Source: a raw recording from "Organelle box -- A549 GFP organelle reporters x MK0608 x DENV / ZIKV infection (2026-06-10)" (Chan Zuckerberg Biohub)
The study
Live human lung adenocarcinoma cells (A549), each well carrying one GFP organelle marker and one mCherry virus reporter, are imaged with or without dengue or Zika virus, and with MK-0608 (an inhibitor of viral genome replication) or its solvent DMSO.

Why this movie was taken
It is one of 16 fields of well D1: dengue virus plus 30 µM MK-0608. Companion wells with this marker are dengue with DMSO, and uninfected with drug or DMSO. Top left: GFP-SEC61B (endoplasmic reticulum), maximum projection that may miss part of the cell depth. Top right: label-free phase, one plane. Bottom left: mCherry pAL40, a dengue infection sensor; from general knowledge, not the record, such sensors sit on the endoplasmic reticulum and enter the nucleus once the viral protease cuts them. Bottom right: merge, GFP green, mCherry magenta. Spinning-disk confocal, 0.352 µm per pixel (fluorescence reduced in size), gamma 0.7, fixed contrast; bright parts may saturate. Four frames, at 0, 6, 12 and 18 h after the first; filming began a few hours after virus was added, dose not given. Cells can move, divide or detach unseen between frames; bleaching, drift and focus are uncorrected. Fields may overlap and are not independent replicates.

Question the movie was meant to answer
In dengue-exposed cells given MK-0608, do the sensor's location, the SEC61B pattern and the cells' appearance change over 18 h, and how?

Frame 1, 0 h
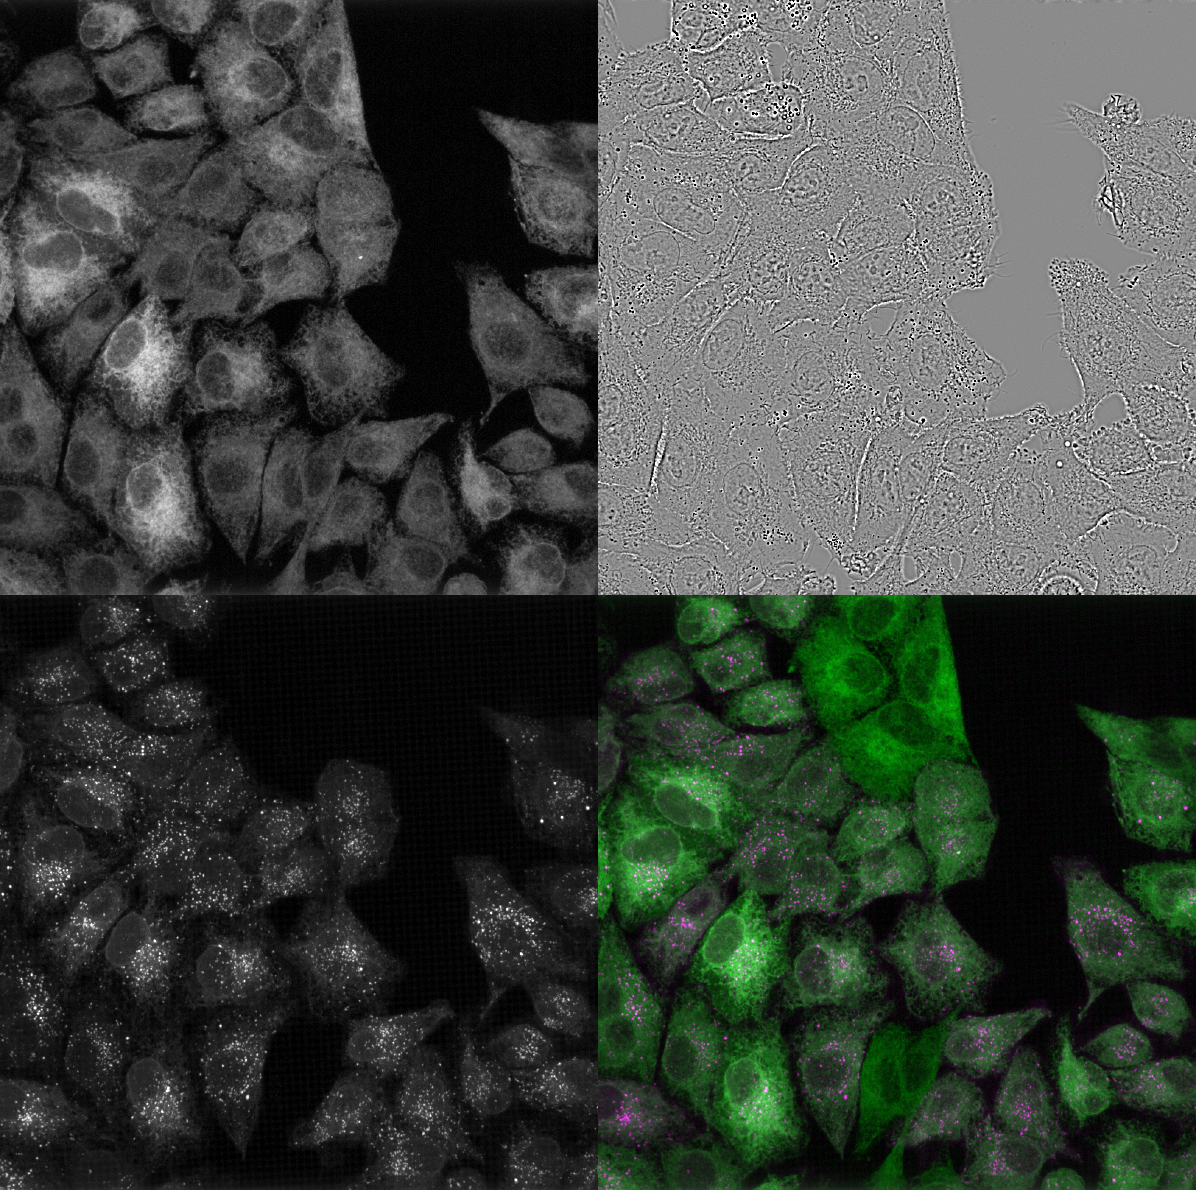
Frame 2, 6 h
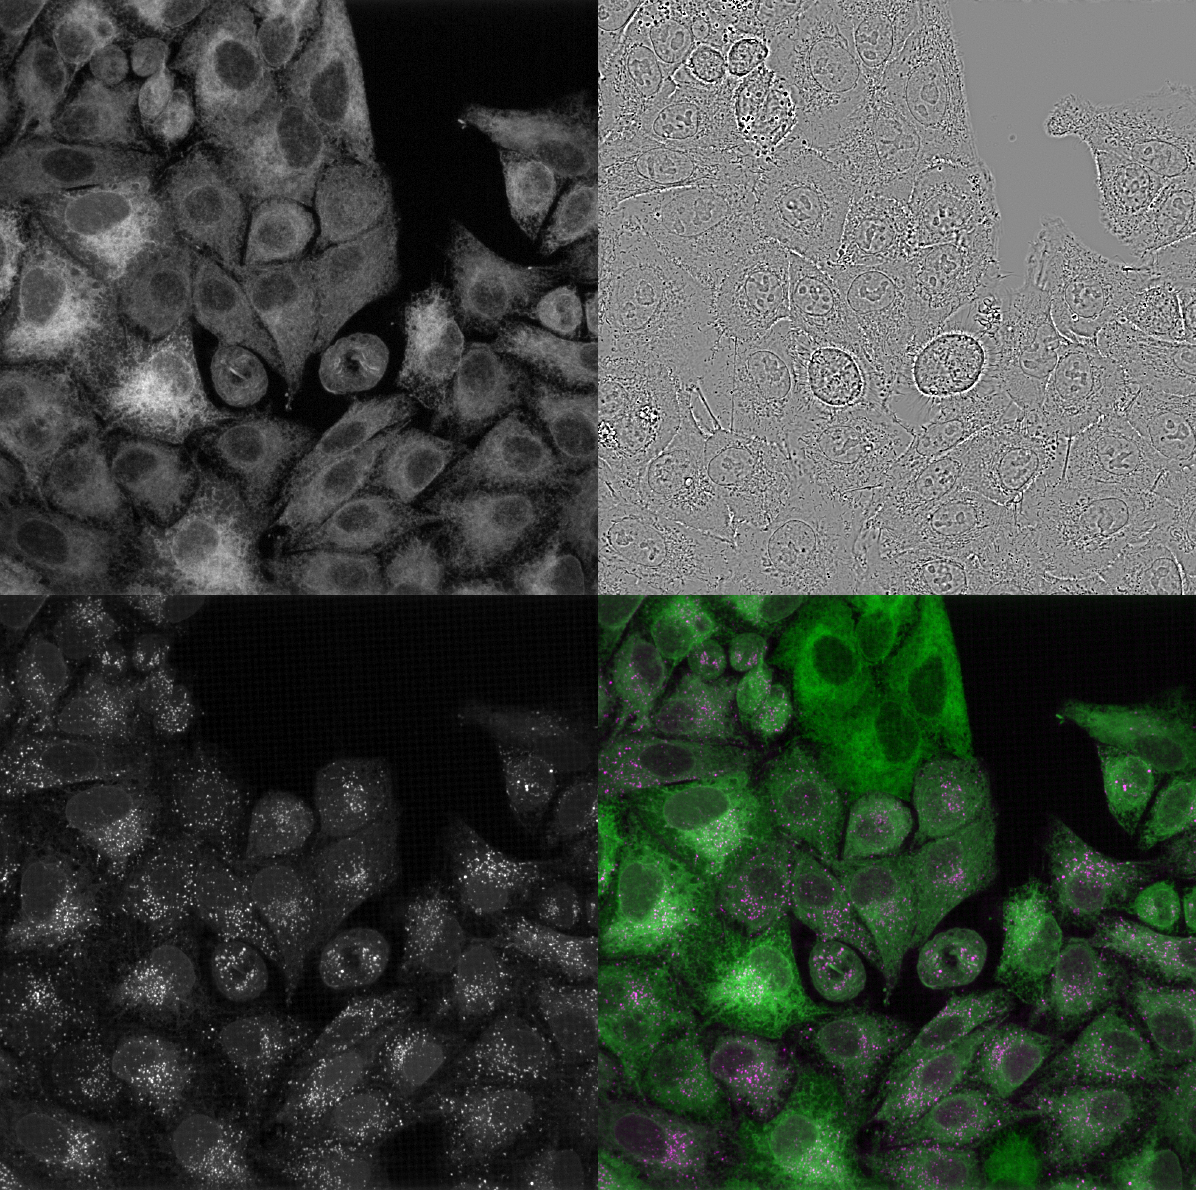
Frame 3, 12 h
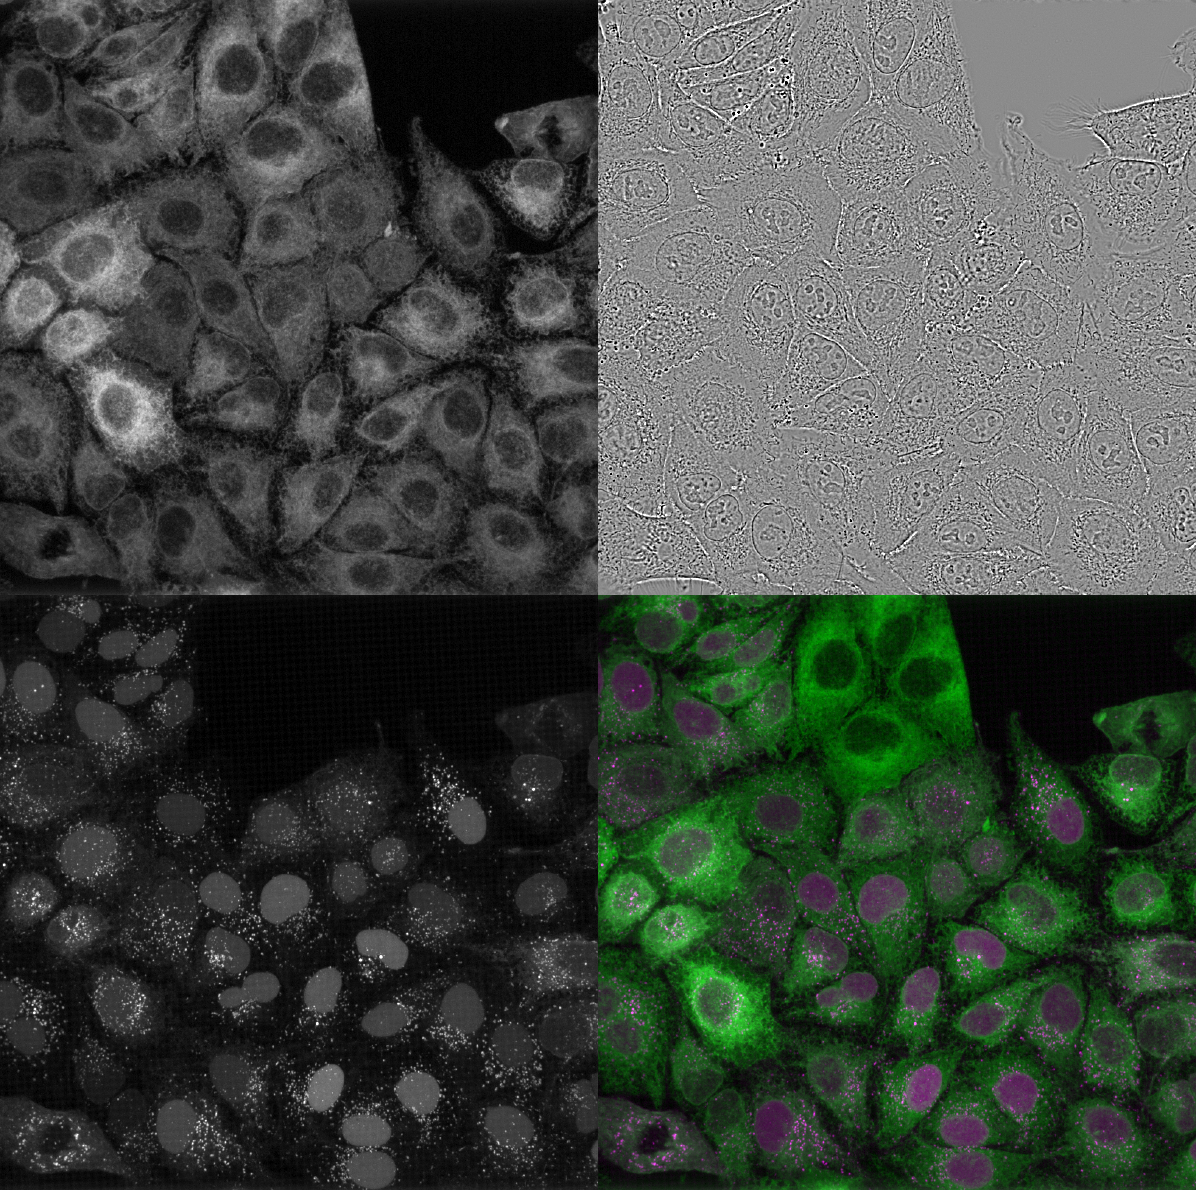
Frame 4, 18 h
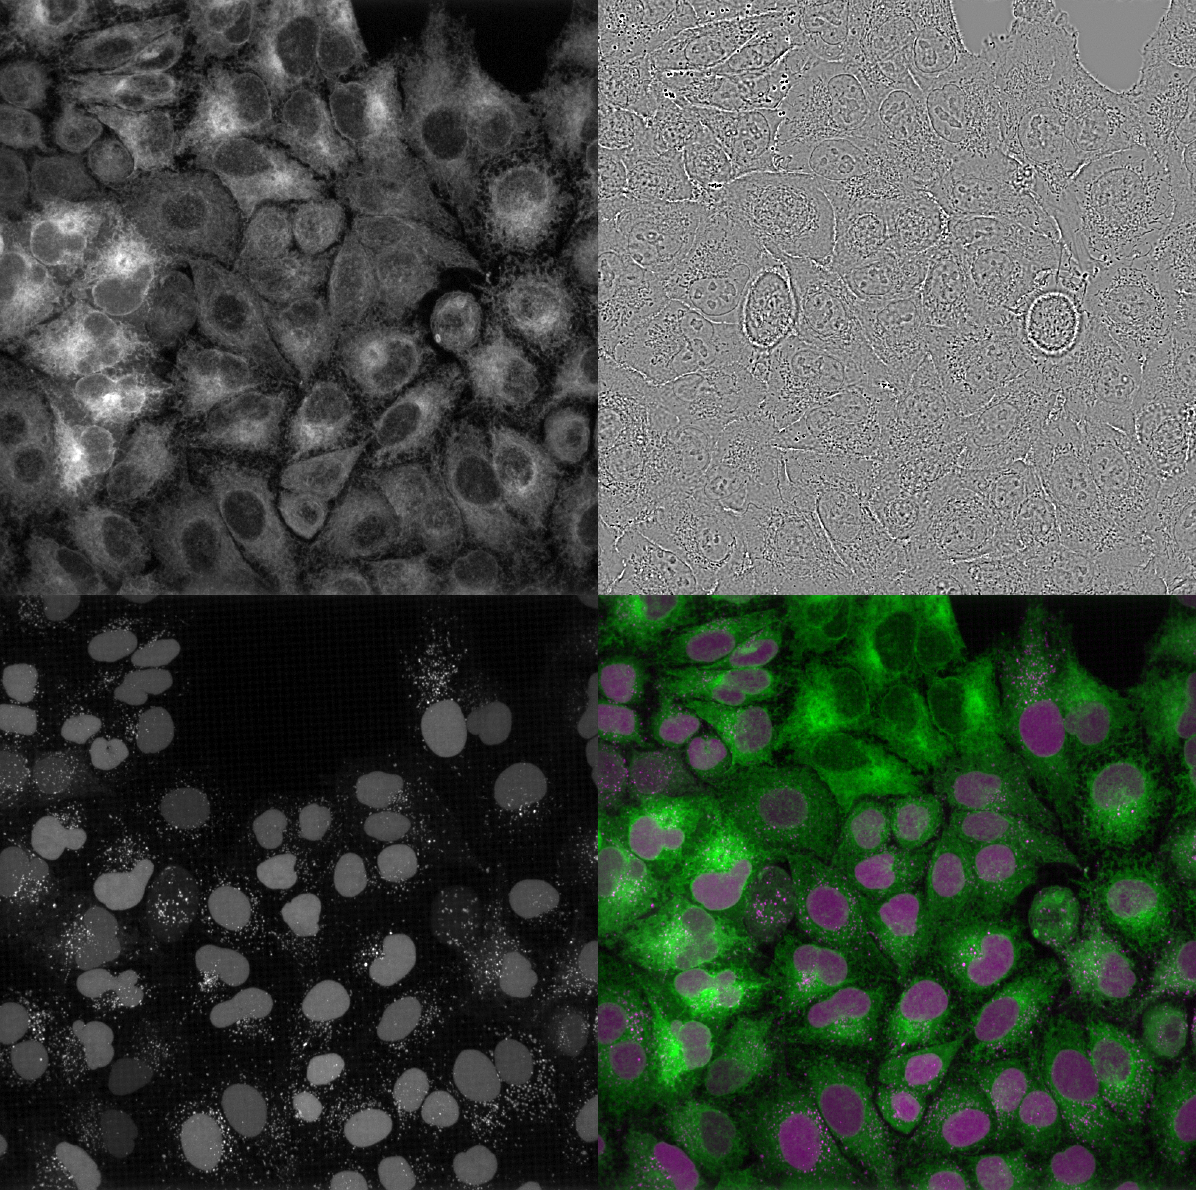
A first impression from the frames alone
Lobed nuclei may form when cells leave mitosis while infected, rather than by slow ER pressure in interphase. Seen: most clearly notched nuclei at 12 h lie where two cells were rounded at 6 h. The most lobed nuclei at 18 h lie where compact SEC61B-bright cells, one with a ragged SEC61B-free centre, sat at 12 h. Many filled nuclei in flat cells that show no sign of recent division stay oval. Known: ER must be cleared from chromosomes before the nuclear envelope reforms, and ER kept among chromosomes can give misshapen nuclei. Inference: virus-reorganised ER may clear poorly, so division fixes a lobed shape. The 6 h gaps leave lineage unproven, and uninfected cells also have notched nuclei.

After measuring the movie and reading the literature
Some lobed nuclei follow division, infected or not
A few cells that appear to have divided between frames have lobed nuclei, but this was seen in uninfected cells too, and some dengue-exposed cells divided into smooth oval nuclei, so these movies do not show that the virus or faulty division causes the shape.

The first reader proposed that dengue-infected cells get lobed nuclei on leaving mitosis, because remodelled ER clears poorly, and not by slow ER pressure in interphase. The decisive tests, continuous lineage, a chromatin marker, matched uninfected counts and a division block, cannot be run on four frames 6 h apart. My attempt at matched counts failed validation. All lineages below are inferred.

The shapes are there. Beside the two mitotic cells of 6 h, 2 of 4 candidate daughters are clearly notched or bilobed at 12 h. Five SEC61B-bright cells at the left have lobed or notched nuclei at 18 h. Four of these lie where two large oval nuclei sat at 12 h, better candidates as mothers than the compact cells the reader named. In the dengue+DMSO field C1_0 one oval nucleus is replaced by two lobed ones and a second case is probable. Of 12 C1_0 nuclei matched by eye without division, 11 kept or gained solidity. These results favour some link with division.

The infection part fails on the reader's own criterion. In one of two uninfected fields, 2 of 2 bright cells that I traced are replaced by two cells with lobed, notched or multipart nuclei; the other uninfected field has many lobed nuclei. In the infected main movie, 3 of 3 other traced sister-like pairs are smooth, all six nuclei 0.96-0.97.

The division part is not secure either. One of the two uninfected mothers was already notched before dividing, having been oval at 0 and 6 h, so its lobing arose with no visible division. One possible C1_0 division gives smooth nuclei. Small nuclei are less often lobed than large in the main movie (0 of 10 against 5 of 16) but more often in C1_0 (9 of 23 against 2 of 12), with no correlation. Bright SEC61B did not predict lobing. Lobes were also present at 0 h in dengue and uninfected wells, so sensor filling reveals older shapes.

Projection could produce some cases: overlapping lobes, two nuclei in one cell or touching neighbours would look lobed in both channels. The 6 h gaps could swap neighbours.

My reading is that this line has lobed nuclei at baseline, and some appear after division, infected or not. Cause and mechanism are untested; ER clearance was not measured. The record reports nothing of this. The nearest paper opened, PMC7773337, shows membrane kept on mitotic chromatin misshaping nuclei, without a virus. What is left as new is a few apparent instances in this cell line.

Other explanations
1. Infection-specific failure to clear remodelled ER at mitotic exit (first reader), about 0.1. For: in C1_0 one nucleus (0.98, 1599 px) is replaced by two of 0.93 and 0.80; a second probable case goes from 0.97 to 0.86 and 0.82; in the main movie two oval nuclei are probably replaced by four lobed ones. Against: 2 of 2 traced uninfected mothers give lobed daughters; 3 of 3 other traced main-movie pairs are smooth; the mitoses inspected mostly leave a dark chromosome zone in SEC61B with or without infection. A bright SEC61B streak crosses one main-movie mitosis, and a bright sheet borders the zone in an uninfected one. ER clearance itself was not measured.
2. Interphase shaping by ER, about 0.3 as a contributor. For: C1 cells hold SEC61B masses in nuclear concavities; one uninfected nucleus became notched between 6 and 12 h without visible division. Against: of 12 C1_0 nuclei matched by eye from 12 to 18 h, 11 kept or gained solidity and 1 lost 0.02 (labels). Nuclei that changed greatly would be harder to match, so this is biased, and it covers one movie and one interval.
3. Older shapes made visible when the sensor fills nuclei, about 0.7 as a contributor: lobes show in SEC61B at 0 h; some C1_0 nuclei were notched at 0-6 h.
4. Projection: overlapping lobes, two nuclei in one cell or touching neighbours can look like one lobed nucleus in a maximum projection. Not excluded; about 0.2 for a share of cases, including the two-part nuclei of a check.

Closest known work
Nearest: PMC7773337 (opened at passages). Excess LAP1 stops membrane leaving mitotic chromatin and gives aberrant post-mitotic nuclei; other inner nuclear membrane proteins did not, and it cites earlier membrane-chromatin tethering with the same outcome. Same: nuclei misshapen after mitosis. Differs: no virus, a specific chromatin-binding protein, membrane retention demonstrated; here it is not.
PMC9640912 (opened at passages): cleavable ER reporter entering the nucleus in live dengue infection, with ER expansion. The passages returned do not treat nuclear shape or mitosis.
PMC9066052 (abstract only): misaligned chromosomes ensheathed in endomembranes missegregate. No virus.
PMC7708840, PMC8699624, PMC13517270 (openings only): Zika central ER matrix, toroidal viroplasm, juxtanuclear replication compartment. The text seen does not mention lobing after division.
Left as new: only some apparent instances in SEC61B-GFP A549 cells. No new mechanism and no virus effect is established.

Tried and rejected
A tree classifier meant to outline nuclei from SEC61B alone, so uninfected and infected nuclei could be measured alike, failed on held-out nuclei (median overlap 0.24; 14 of 119 above 0.75). So uninfected nuclei have no solidity values and were judged by eye, unblinded. The first sensor segmentation merged puncta and neighbours; the second still merges touching nuclei. Size as a stand-in for recent division gave no correlation with solidity, and the small/large split points in opposite directions in the main movie and C1_0. Field percentages of lobed nuclei were not used to rank treatments. All 40 calls were used, so no further test was possible.

